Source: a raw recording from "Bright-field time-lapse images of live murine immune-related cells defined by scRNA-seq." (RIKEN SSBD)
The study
The depositors filmed single live mouse cells, then isolated them with an automated cell picker and assigned each cell's type by single-cell RNA sequencing. One set covers three cell lines (T cell, leukemia, hematopoietic progenitor); the other covers primary blood CD4+ T, CD8+ T and B cells.

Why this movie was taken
It is one of many recordings in a collection linking label-free movies to sequencing-defined cell types, and was not chosen for a particular event. It shows one cell typed as leukemia line; the three lines were imaged as a mixture (inferred from the file name). Greyscale bright field, single focal plane, Nikon Ti2-E, 20x objective; brightness is optical contrast and depends on focus, with no reporter. 30 frames, 1 min apart, 0 to 29 min. The field is 32 x 32 µm, enlarged 4x to 0.08 µm per pixel, with fixed contrast and no averaging. The crop appears re-centred on the cell in each frame (inferred), so travel across the dish cannot be read. No treatment or stimulus is recorded; medium, temperature and substrate are unknown.

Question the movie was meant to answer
What do the shape, outline and internal texture of this cell look like over 29 min, and do they change?

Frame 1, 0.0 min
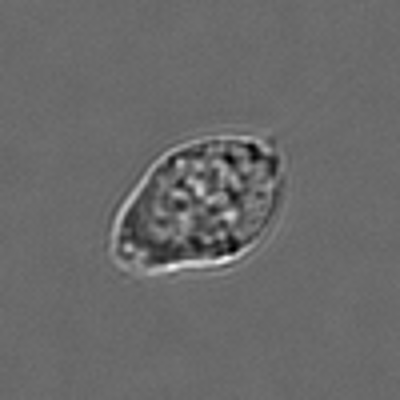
This is a single mouse leukemia cell, a transformed blood cell whose plasma membrane is backed by a thin actomyosin cortex. Inside, a large nucleus usually leaves little room for cytoplasm holding mitochondria, vesicles and other granules. In leukocytes generally, even cortical tension rounds a suspended cell, while actin polymerisation at one side and myosin contraction at another give it a front and a rear. Such shapes can turn over within minutes, so one frame per minute should catch remodelling of the cortex and reshuffling of the contents. With no stimulus recorded, the movie probes the cell's spontaneous behaviour.

The cell is now polarised rather than round: about 16 by 10 µm, broad at one end and tapering to a blunt, narrower end, with a slightly concave flank beside the taper. Cortical tension or adhesion is therefore probably uneven around it. A very faint, straight line leaves the shoulder of the broad end; if it is a retraction fibre, a thin membrane tether drawn out behind a moving cell, the broad end is the rear and the narrow end the front, but one frame cannot settle this. The membrane looks continuous and free of blebs, which argues against overt death. Coarse texture fills the middle, probably organelles overlying or surrounding a nucleus whose border I cannot trace, while a smoother zone at the broad end may be organelle-poor cytoplasm and a few granules sit in the narrow tip.

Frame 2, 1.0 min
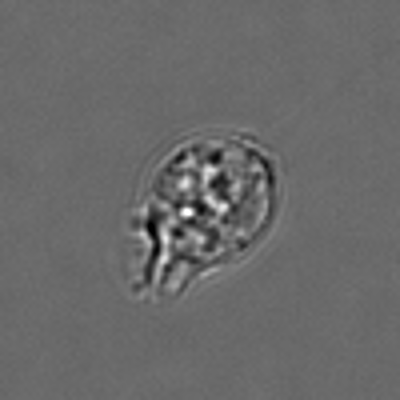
The cell has reorganised its cortex within a minute, rounding its body while the narrow end becomes a thin, folded membrane skirt. The body is now about 11 µm across, and the former taper carries long ridges and a ragged edge with a few short, fine projections. Ridges like these fit membrane ruffles, in which branched actin networks push the membrane out and the sheet buckles or lifts. The granules that sat in this tip can no longer be made out, as expected if a dense actin meshwork excludes organelles. That favours an active, protruding front over a contracted rear, although a rear retracting quickly could also wrinkle spare membrane. The rounding of the body probably reflects cortical tension, perhaps with loss of adhesion along the flanks.

Organelles inside seem to be in fewer, coarser clumps, but the paler outline suggests focus also shifted, so their rearrangement is uncertain. The smoother zone at the broad end persists.

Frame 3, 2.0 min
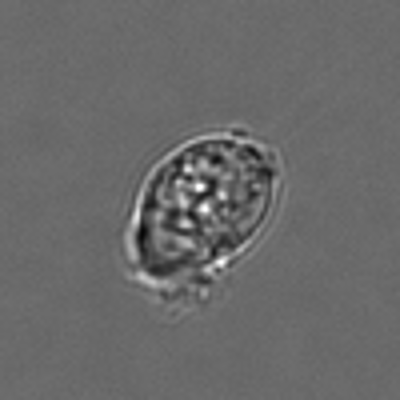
The leukemia cell has replaced its folded skirt with a thicker, rounded lobe continuous with the body, making an oval of about 15 by 10 µm and largely erasing the concave flank. Cytoplasm probably flowed into the space under the ruffle as its actin network loosened or cortical contraction pushed contents toward it. This fits an advancing front: against the faint, fixed background pattern the whole cell has also shifted 3 to 4 µm toward this end, although stage repositioning could account for part of one step. The ruffle could instead have folded back into the body. The rounding seen a minute ago was therefore transient.

A ragged fringe of small projections remains only beside this lobe, so membrane activity there has become confined to one side. The lobe's outermost part is still poor in granules, suggesting that organelles lag behind the cytoplasm. The opposite end now has a slightly uneven margin, perhaps small membrane folds. The organelle texture looks finer, but the sharper, brighter outline points to refocusing, so the apparent clumping earlier was probably partly optical.

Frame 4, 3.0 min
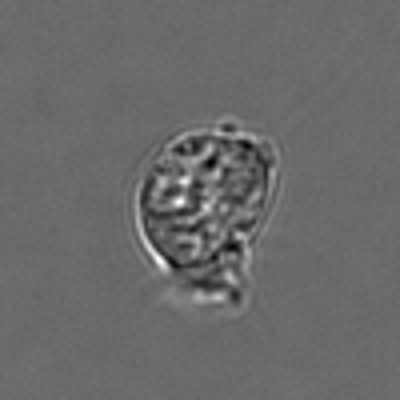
The cell has moved its protrusive activity round the same end. The smooth lobe has been drawn back into a rounder body, about 11 µm across, and a new skirt about 3 to 4 µm long now extends from where the ragged fringe was. A curved border separates body from skirt, and its far edge is blurred, as if a thin sheet lies above or below the focal plane. Probably cortical contraction rounded the lobe while actin assembly continued at the fringe. The cell could also have rolled, bringing an existing fold into profile. The lobe's short life shows that single protrusions here do not last, yet the body again shifted about 2 µm toward this end relative to the background, so repeated ruffling and withdrawal may still belong to an advancing front.

At the opposite end, the uneven margin has become a small knob, 1 to 2 µm wide, with a shallow bulge nearby. These may be small blebs or membrane folds. Organelle clumps have also changed position and pattern, consistent with cytoplasm being redistributed, though rolling or refocusing could contribute.

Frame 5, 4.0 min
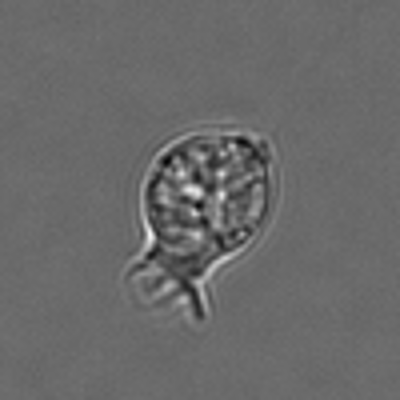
The cell has spread its skirt into a wider, ribbed fan, about 7 µm across, joined to the rounded body by a tapering neck, and it has travelled: relative to the fixed background, the body lies about 8 µm further toward the fan's end than a minute ago. The ruffling end is therefore leading. One rib about 3 µm long marks one edge and a shorter, curled arm the other, with fainter ridges in the sheet between them. The long rib could be a bundle of actin filaments stiffening the sheet, or simply a fold seen edge-on. Both flanks now curve inward at the neck, probably because cortical tension rounds the body while the fan holds out membrane beside it. Adhesion at the fan could pull the body forward; a tethered rear at this end fits poorly with the direction of travel. The return of ridges at this end supports repeated ruffling at a persistent site.

Cytoplasm in the neck is relatively smooth, and large organelle clumps remain in the body, as if the narrowing or its actin holds them back. At the opposite end, the small knob has gone while the shallow bulge persists, fitting a short-lived bleb or a flattened fold.

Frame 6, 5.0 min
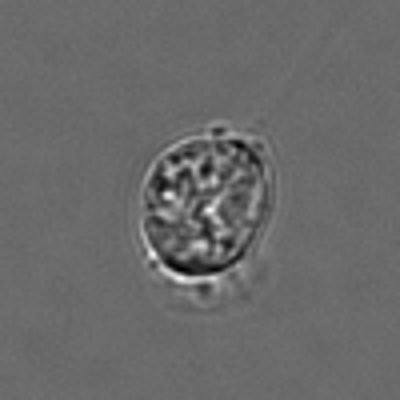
The cell has collapsed the ribbed fan and absorbed its neck, becoming a convex oval about 11.5 by 10 µm. Actin in the fan probably disassembled while cortical tension pulled the neck's cytoplasm into the body; loss of an adhesion there could also have let the flanks spring outward. A faint, blurred fringe still reaches 2 to 3 µm beyond this end, with a small dark spot near its base, so part of the sheet may persist out of focus, and a roll of the cell cannot be excluded. The body nevertheless moved 2 to 3 µm further toward this end relative to the background. Collapse of a sheet therefore does not stop travel: the front is probably lasting even though each sheet is brief.

Organelle clumps now lie closer to this end, behind a smooth crescent that could be organelle-poor cortex or an optical effect of the steeper edge. Along one flank, a smoother region bounded by a bent line may be part of the nucleus. At the opposite end, a new knob about 1 µm wide suggests another small bleb or fold.

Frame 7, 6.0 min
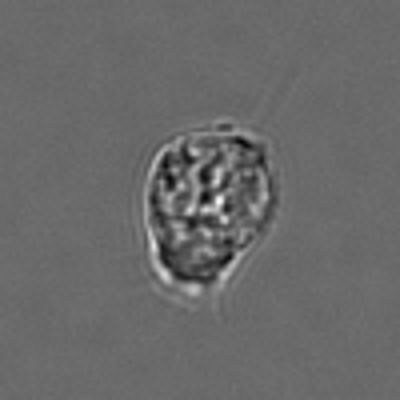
The leukemia cell has become polarised again, pushing a blunt, tapering lobe out at the same active end, so the body is now pear-shaped, about 12.5 by 10 µm, and it has shifted about 3 µm further that way relative to the background. Both flanks run nearly straight into the lobe, one sloping more steeply. Cytoplasm probably flowed toward a locally weakened cortex or into the base of the remaining sheet, while cortical tension narrowed the flanks. The blurred fringe has given way to a short, thin skirt and a fine line at the tip, perhaps membrane folds.

The lobe is fairly smooth and organelle clumps remain behind it, again suggesting that they lag. The dark crescent has thinned to a rim, so it was probably partly optical. The smoother flank region persists, but its bent border is lost, which weakens its reading as nucleus.

The opposite end has flattened and its knob is lower and broader. A straight line now shows clearly beyond its shoulder for several µm and runs into the bright halo around the cell. Pointing away from the direction of travel, it is probably a retraction fibre, which would make this end the rear.

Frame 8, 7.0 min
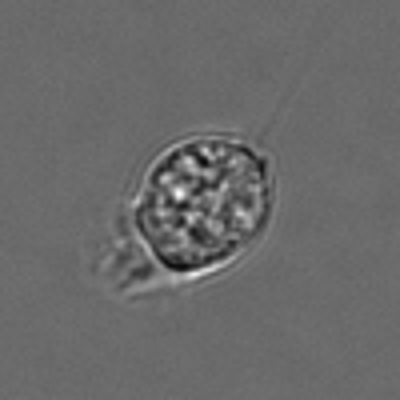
The cell has ended its lobe phase and gone back to ruffling: the body has pulled in to a rounder oval, about 11.5 by 10 µm, and a ribbed skirt 4 to 5 µm long now projects from the side of that end. Cortical tension probably returned the lobe's cytoplasm to the body while actin assembly spread a thin sheet beside it. The body moved about 5 µm relative to the background, obliquely toward the skirt, so the side carrying the sheet was also the leading side. The nearly straight body border at the skirt's base fits a cortex holding organelles back. The skirt's smooth lower edge runs on from the flank, so a roll bringing an existing fold into profile remains possible.

Granules now fill the body more evenly, and the smooth lobe zone has gone with the lobe.

The opposite end has rounded and lost its knob, but the straight line still leaves its shoulder, roughly opposite the skirt. It has swung by about 15° since 2 to 3 min while staying at the same shoulder as the cell travelled, which a straight mark on the dish would not do. A retraction fibre, and hence a rear at this end, is now the better reading.

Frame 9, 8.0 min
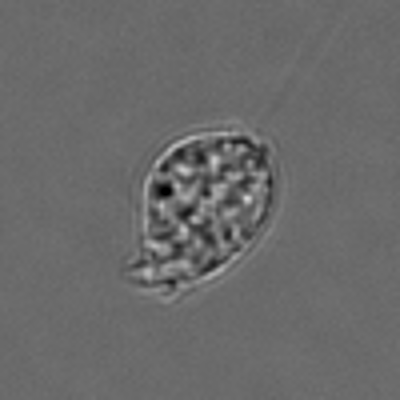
The leukemia cell has filled its active end again, replacing the ribbed skirt with a broad taper and becoming a teardrop about 15 by 10 µm. Cytoplasm probably moved into the space under the sheet as its actin meshwork loosened or cortical tension pushed contents forward. The body also advanced 2 to 3 µm toward this end. The nearly straight border at the skirt's base has gone, and granular texture now runs almost to the tip. Organelles therefore do not always lag behind this end, perhaps because the barrier opened. Only a pointed, 1 to 2 µm fringe and a small knob beside it remain, so ruffling is again confined, although a roll could have hidden part of the skirt.

Near one flank, a round, dark granule lies close to where a bright one sat; it may be the same vesicle or lipid droplet, its contrast reversed by a change in focus or depth.

Beyond the opposite end, the line now shows a dark core with bright rims and runs from near the edge of the field to within about 1 µm of the cell, where the bright halo hides its end. Direct contact cannot be resolved, but a retraction fibre remains the best reading.

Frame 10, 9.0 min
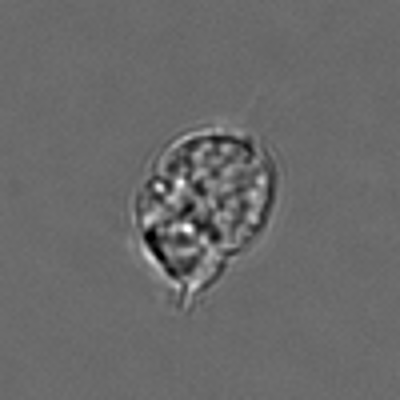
The leukemia cell has pulled in its teardrop and divided its outline into a rounder body and a blunt lobe at the active end, 4 to 5 µm deep, making the whole about 12.5 by 11 µm. Its advance paused, and the body even moved back by 1 to 2 µm, a step small enough to be partly stage error. A notch on each flank marks the junction. Cortical tension probably rounds the body while cytoplasm fills the lobe past a stiffer band of cortex, although a partly overlapping membrane fold could give the same outline.

The pointed fringe has given way to a thin stalk at the tip, about 2 µm long, perhaps a collapsed ruffle, an actin bundle or a tether to the dish. A straight, dense edge along one side of the lobe fits a fold seen edge-on or bundled actin.

The coarsest granules now lie in the lobe and near its base, with finer texture in the body, so this lobe does not exclude organelles. The flank granule is bright again, supporting focus-dependent contrast. Beyond the opposite end the fibre is fainter and traceable for only a few µm, next to the cell; it may have tilted out of focus.

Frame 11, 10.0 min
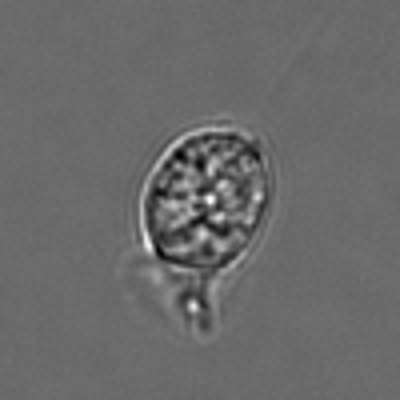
The leukemia cell has resumed its advance, moving 6 to 7 µm toward the active end relative to the background, and has absorbed its blunt lobe into a smooth oval body, about 11.5 by 10 µm. The stalk at that end has become a thicker process about 5 µm long. Both flank notches have gone, so cortical tension probably drew the lobe's cytoplasm into the body past a relaxed constriction; if the notches came from a membrane fold, it has flattened or rolled out of view. Because the body moved toward the process, it is probably a forward protrusion built by actin assembly, or an attachment the body is drawing itself toward, rather than a tail left by a withdrawing body. A blurred veil beside it, up to about 4 µm wide, suggests a ruffle seen partly edge-on.

The process carries a bright spot about 1 µm across, perhaps a trapped vesicle or a curled membrane tip. A sharp cortical border separates it from the body, where coarse granules are now spread throughout. The bright flank granule is no longer recognisable at its former site, consistent with internal mixing or a roll.

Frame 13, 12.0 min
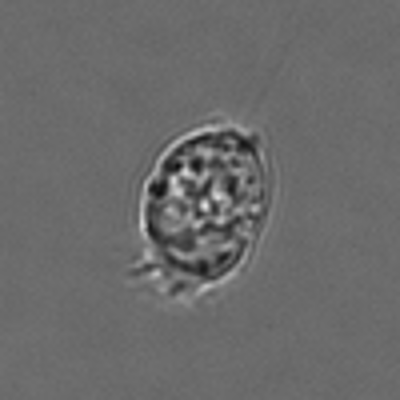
The leukemia cell has completed another fill-and-ruffle cycle at its active end while advancing about 8 µm that way in two minutes. By 11 min the process and veil had gone and the body had lengthened to about 13.5 by 10 µm, with granules reaching a smooth, rounded tip. Cytoplasm probably flowed into the process and sheet, or cortical contraction absorbed them. By 12 min the body had shortened to about 12.5 µm and a new skirt, 2 to 3 µm long with two short ribs, stood beside this end, fitting renewed actin assembly, though a roll could have exposed a fold. Sheets that come and go while the body keeps advancing fit a crawling cell whose front renews itself.

Near one flank, a ring-like body 2 to 3 µm wide sits about where a bright patch lay at 11 min. It could be a vacuole, perhaps a macropinosome made by ruffling, or overlapping organelles coming into focus.

At the opposite end, small knobs persist and the line is clear again, running from the edge of the field into the halo at the cell's shoulder. It still trails the direction of travel, as expected of a retraction fibre.

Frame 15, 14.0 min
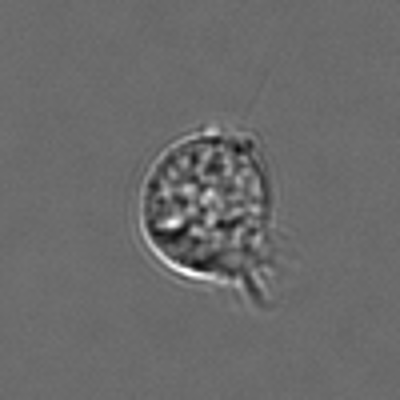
The leukemia cell has switched its ruffling to the other side of the active end, and has moved on by 6 to 7 µm, more of it in the second of these two minutes. The skirt first shrank to a tuft 1 to 2 µm long at the tip by 13 min. By 14 min a straight process about 3 µm long, with finer ribs and a blurred fringe, stood at the opposite corner, and the skirt's former side had become smooth and convex. Actin assembly probably died down on one side and restarted on the other while cortical tension smoothed the vacated membrane and rounded the body to about 12 by 10 µm. The dark shoulder knob at the far end kept its place, which argues against the whole cell turning in plane, though a roll about its long axis could still swing one skirt across.

The ring-like body was lost by 13 min, and a bright, elongated patch now lies near that flank. This weakens the vacuole reading, but refocusing could hide one. The line at the far end runs to within about 1 µm of the shoulder. It has swung by only a few degrees, so the rear and its fibre hold steady while the front changes sides.

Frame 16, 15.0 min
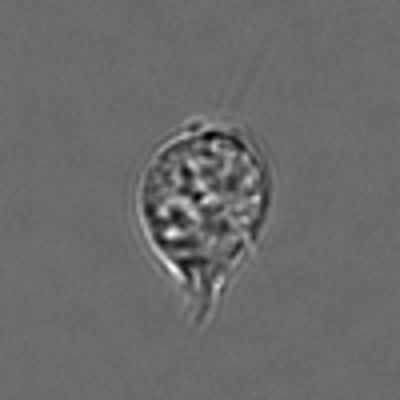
The cell has drawn its active end into a taper and gathered the scattered ribs into a single sheet on its long axis. The body is now a teardrop, about 13 by 10 µm, and two ribs converge through a narrow process about 4 µm long, fitting a fan folding together or actin bundles merging as cortical tension narrows the flanks. A dark band at its base may be cortex holding granules back. At the corner that carried the previous process, only a thin oblique line crosses the flank, probably a residual fold. This minute of remodelling brought almost no advance, under 1 µm.

At the far end, a low cap about 2 µm wide now lies beside the former bright knob's site, and the shoulder knob is flattened. Both ends' structures shifted toward the same flank, so a partial roll about the long axis is plausible, although the bright flank patch barely moved.

A partial ring with a dark centre now borders that patch, partly reviving the vacuole reading; clustered organelles could look alike. The fibre beyond the far end is well contrasted and still reaches the halo at the cell's edge.

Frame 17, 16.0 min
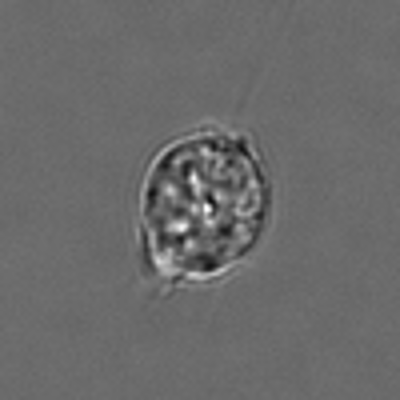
The leukemia cell has withdrawn its taper and the process on its long axis, rounding the body to about 12 by 10 µm and leaving ruffling at one corner of the active end. Actin in the sheet probably disassembled while cortical tension drew the neck back. A thin process about 3 µm long now stands at that corner, and a narrow fold, 3 to 4 µm long, lies along the adjoining flank. The opposite corner is smooth and has lost its oblique line. The sheet may have swung sideways and laid part of itself against the body, or new actin assembly may have begun there. The body again barely moved, so remodelling of the front continues without net advance.

At the far end, the low cap has faded and the dark shoulder knob is distinct again. The two ends' structures shifted toward opposite flanks, which fits a slight in-plane turn better than a further roll, although the bright patch again barely moved.

The partial ring beside that patch is gone, and a smaller ring now appears near the other flank, so clustered organelles or focus are likelier than a lasting vacuole. The far-end fibre keeps its angle and still runs to the cell's edge, as expected while the cell is stalled.

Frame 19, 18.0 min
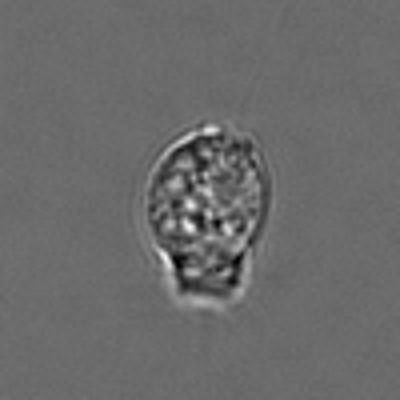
The leukemia cell has run another ruffle-and-fill cycle at its active end. By 17 min the thin corner process had been replaced by a ribbed skirt about 4 µm long and nearly as wide, with one rib continuous with the flank. By 18 min this had become a squared lobe about 5 µm wide and 4 µm deep on the cell's long axis, making the whole about 14 by 9.5 µm. Actin assembly probably spread the sheet, then cytoplasm moved into it as the ribs disassembled. Granular texture inside the lobe supports filling, though overlapping folds could mimic it. The body slipped back slightly and then forward, gaining under 2 µm in all, so even a large lobe carried it little. The inward-curving shoulders suggest a stiffer cortical band, and the flat end with a blurred rim could be a remaining thin sheet or out-of-focus edge.

Coarse granules now lie along one flank and above the neck, leaving a finer-textured region near the other flank, possibly nucleus. The bright far-end knob has returned. The fibre there was clear at 17 min and fainter at 18 min, probably through focus, and still lines up with the cell's shoulder.

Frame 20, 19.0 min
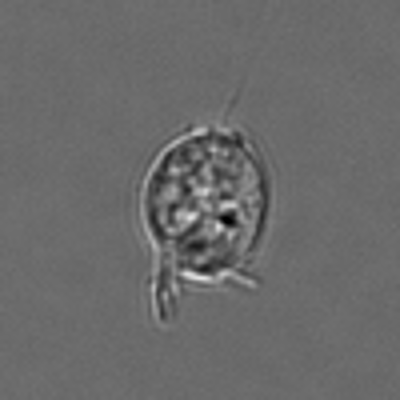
The leukemia cell has withdrawn the middle of its squared lobe but left its two sides as separate processes, rounding the body to about 12 by 10 µm. Cortical tension probably drew the lobe's cytoplasm back while actin bundles, or adhesions, held the corners out. One process, nearly 2 µm wide and forked near its tip, extends almost 4 µm beyond the body, and its base overlaps the flank. The other is a single thin rib about 3 µm long, splayed outward. Because both stand close to the lobe's former edges, the ribs may have persisted there, so my earlier idea that they disassembled during filling is less secure; a partial roll exposing folds could also contribute.

A dark spot over 1 µm wide now lies where smaller bright and dark granules sat, probably a vesicle or droplet changing depth or focus.

At the far end, the faint line has returned and comes within about 0.5 µm of the membrane. That strengthens the retraction-fibre reading, though contact remains unproven.

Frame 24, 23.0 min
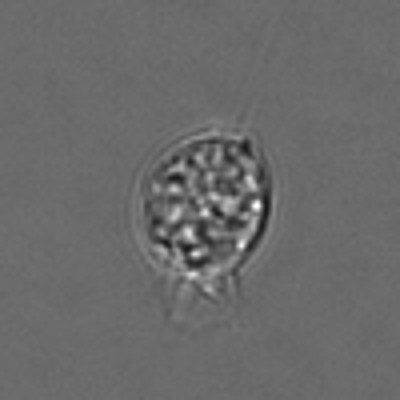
The leukemia cell has run another ruffle-and-fill cycle almost on the spot, moving its ruffling to one corner of the active end and then back to the long axis while the body shifted only 1 to 2 µm in four minutes. By 20 min both separate processes had gone, and a blunt, granular lobe with a ragged fringe filled the forked one's corner. Their rapid loss makes durable adhesions unlikely. By 21 min the body had rounded and a blurred skirt stood at that corner. A tapered body with a short tuft followed at 22 min, then a ribbed fan about 4 µm long and 6 µm wide at 23 min. Actin sheets probably assemble and collapse while cortical tension shuttles cytoplasm, though small rolls could help shift the skirt. Ruffling alone therefore does not move the cell; perhaps the sheets fail to grip the dish.

The large dark spot shrank and was lost, and a ring near one flank lasted only one frame, again favouring moving or refocused organelles over a lasting vacuole.

The far-end shoulder knob persists, so this end is steadier. The fibre runs to the cell's edge in every frame and keeps its angle to within a few degrees, fitting a stalled cell still tethered at its rear.

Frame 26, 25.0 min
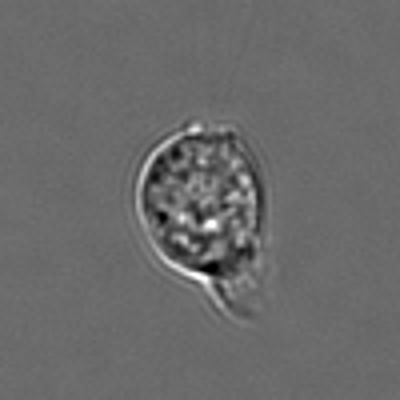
The leukemia cell has started moving again, and in a new direction. It emptied or folded away its fan and built a new, lopsided skirt, and the body then moved 3 to 4 µm obliquely toward the corner carrying it. By 24 min the ribs had gone, and granular cytoplasm filled a low, blunt corner beside the flank carrying the far-end shoulder knob. By 25 min a faint, ribbed sheet stood at that corner, bounded by a curved rib about 5 µm long that runs on smoothly from the opposite flank. Actin assembly probably restarted where the corner had filled, while cortical tension drew the body in to about 12 by 10 µm. The rib could be bundled actin or a fold seen edge-on.

A dense patch over 1 µm wide lies at the rib's base, perhaps gathered organelles or thickened cortex.

At the far end, a bright knob has appeared and the dark one has shifted toward it. Since the skirt shifted toward the other flank, a slight in-plane turn may have contributed. The single fibre reached this end at 24 min; by 25 min two faint lines fan out from it, as if one fibre has been re-aimed by the turn and a second drawn out.

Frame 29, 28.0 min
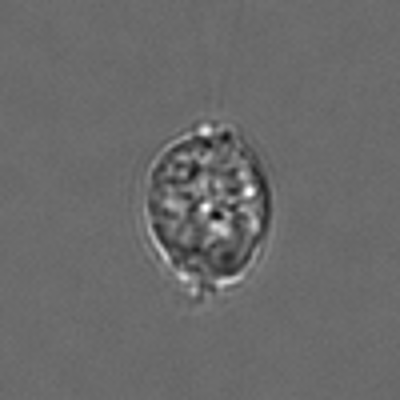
The leukemia cell has dismantled its skirt without visibly filling a lobe, so ruffling and cytoplasmic filling are not always coupled, though a brief lobe could fall between frames. It also kept travelling, about 8 µm toward the active end in three minutes, so a visible lobe is not needed for advance either. By 26 min the curved rib had given way to a blurred sheet across the active end. By 27 min a dense process about 3 µm long stood nearer the other corner, with a dark fold along the flank the skirt had left, and by 28 min only a tuft of 1 to 2 µm remained. The sheet's actin probably disassembled or gathered into a bundle before retracting, while cortical tension held the body at about 12 by 10 µm.

The two far-end knobs and a bright granule near one flank kept roughly their places as the ruffle shifted, favouring local remodelling over a large roll.

Dark clefts between organelles at 27 min had mostly faded by 28 min, when a rounded outline with a dark centre lay near the active end, perhaps a vacuole or overlapping organelles. Two fibres now diverge by about 20° from the region of the far-end knobs, ending within about 1 µm of the cell, probably anchored at separate points behind it.

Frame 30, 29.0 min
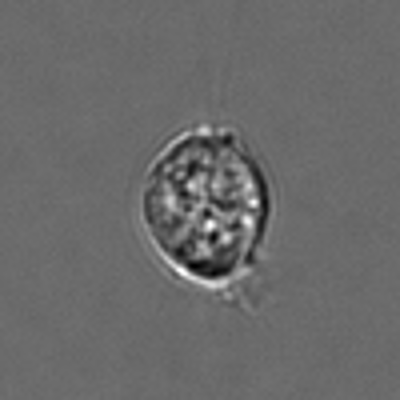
The leukemia cell has moved its ruffling across the active end once more, advancing 1 to 2 µm. The tuft's site is now smooth and convex, and a faint, ribbed skirt 2 to 4 µm long stands at the corner beside the flank with the far-end shoulder knob. Actin assembly probably died down at the tuft and restarted about 4 µm away, while cortical tension held the body near 12.5 by 10 µm. The shoulder knob and the bright flank granules moved 1 µm or less within the cell, again favouring local remodelling over a large roll, though a fold could have swung sideways.

A central pair of bright and dark granules seems to have shifted 1 to 1.5 µm toward the active end, consistent with cytoplasmic flow. A dark crescent replaces the rounded outline there, weakening the vacuole reading, but sharper contrast suggests refocusing.

The two fibres still converge on the far end to within about 1 µm, though the halo hides any contact. Over 29 min, the cell kept one ruffling end and a steadier opposite end, without sustained blebbing or lasting elongation, and ended roughly 56 µm from where it began, having travelled with the ruffling end in front.

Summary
The leukemia cell crawled with its ruffling end in front and thin fibres trailing from its steadier end. Measured against the fixed background pattern, it moved about 44 µm in the first 14 min (3 µm/min), gained only about 3 µm from 14 to 24 min, then turned and moved about 12 µm more, roughly 56 µm in all. Single-minute steps may include stage error. At the front, actin assembly probably pushed out thin sheets, while cortical tension rounded the body and shuttled cytoplasm. The cell was about 16 by 10 µm and tapered at 0 min. It then alternated between a rounded body bearing a ribbed skirt or process (1, 3–4, 7, 10 min) and a granule-bearing taper or lobe (2, 8, 18 min), usually switching within 1–3 min. The squared lobe at 18 min withdrew by 19 min, leaving two side processes. Ruffling moved repeatedly between corners of the front, as at 14, 16, 20–21 and 29 min, and continued through the stall. The rear carried only small knobs, folds and fibres. No division, death or sustained blebbing was seen. Actin, tension and flow are inferred, because nothing was labelled.

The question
The movie answers this partly. Shape and outline are clear: the cell is a rounded to teardrop body, about 10 µm wide, with membrane changing at one end in nearly every frame. Frames at 0, 5, 10, 18 and 29 min show the range, and the shape changes are reversible, with no lasting trend beyond the early loss of elongation. Texture is granular throughout and its pattern changes, but one focal plane cannot separate organelle movement from refocusing or rolling. Nucleus and vacuoles were never securely identified. Travel can be recovered despite the re-centred crop, because the faint background slides past the cell; the pattern probably belongs to the camera or optics, so slow stage drift is not strictly excluded. Three other leukemia cells from this collection also ruffled at one end, and two clearly trailed lines from the opposite end, whereas two T-line cells stayed round without ruffles. That suggests the behaviour is common in the line, from very few cells.

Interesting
1. Ruffling stayed at one end while hopping between its corners. A stable polarity cue may confine short-lived actin activity. The confinement is fairly certain, the cause unknown. In other motile cells, the edge of a stable lamellipodium also protrudes and retracts every one to two minutes (PMC3914813). Image F-actin and active Rac every few seconds, then inhibit Arp2/3.

2. Ruffling and travel came apart. Sheets and lobes kept forming from 14 to 24 min with almost no advance, and the cell travelled from 25 to 28 min without a visible lobe. Adhesion of the sheets, rather than their formation, may set the speed. I am confident of the stall, not of its cause. Image the cell–dish contact, for example by interference reflection, with and without integrin block.

3. The trailing lines are probably retraction fibres, membrane tethers extending from the rear of migrating cells (PMC11473597). The main line stayed at the rear shoulder and swung by about 20° while the cell travelled, held its angle during the stall, and was replaced by two diverging lines after the turn. A fixed dish mark would not behave so. Confidence is fairly high, although the halo hides the last micrometre of contact. Label membrane and check uncropped frames.

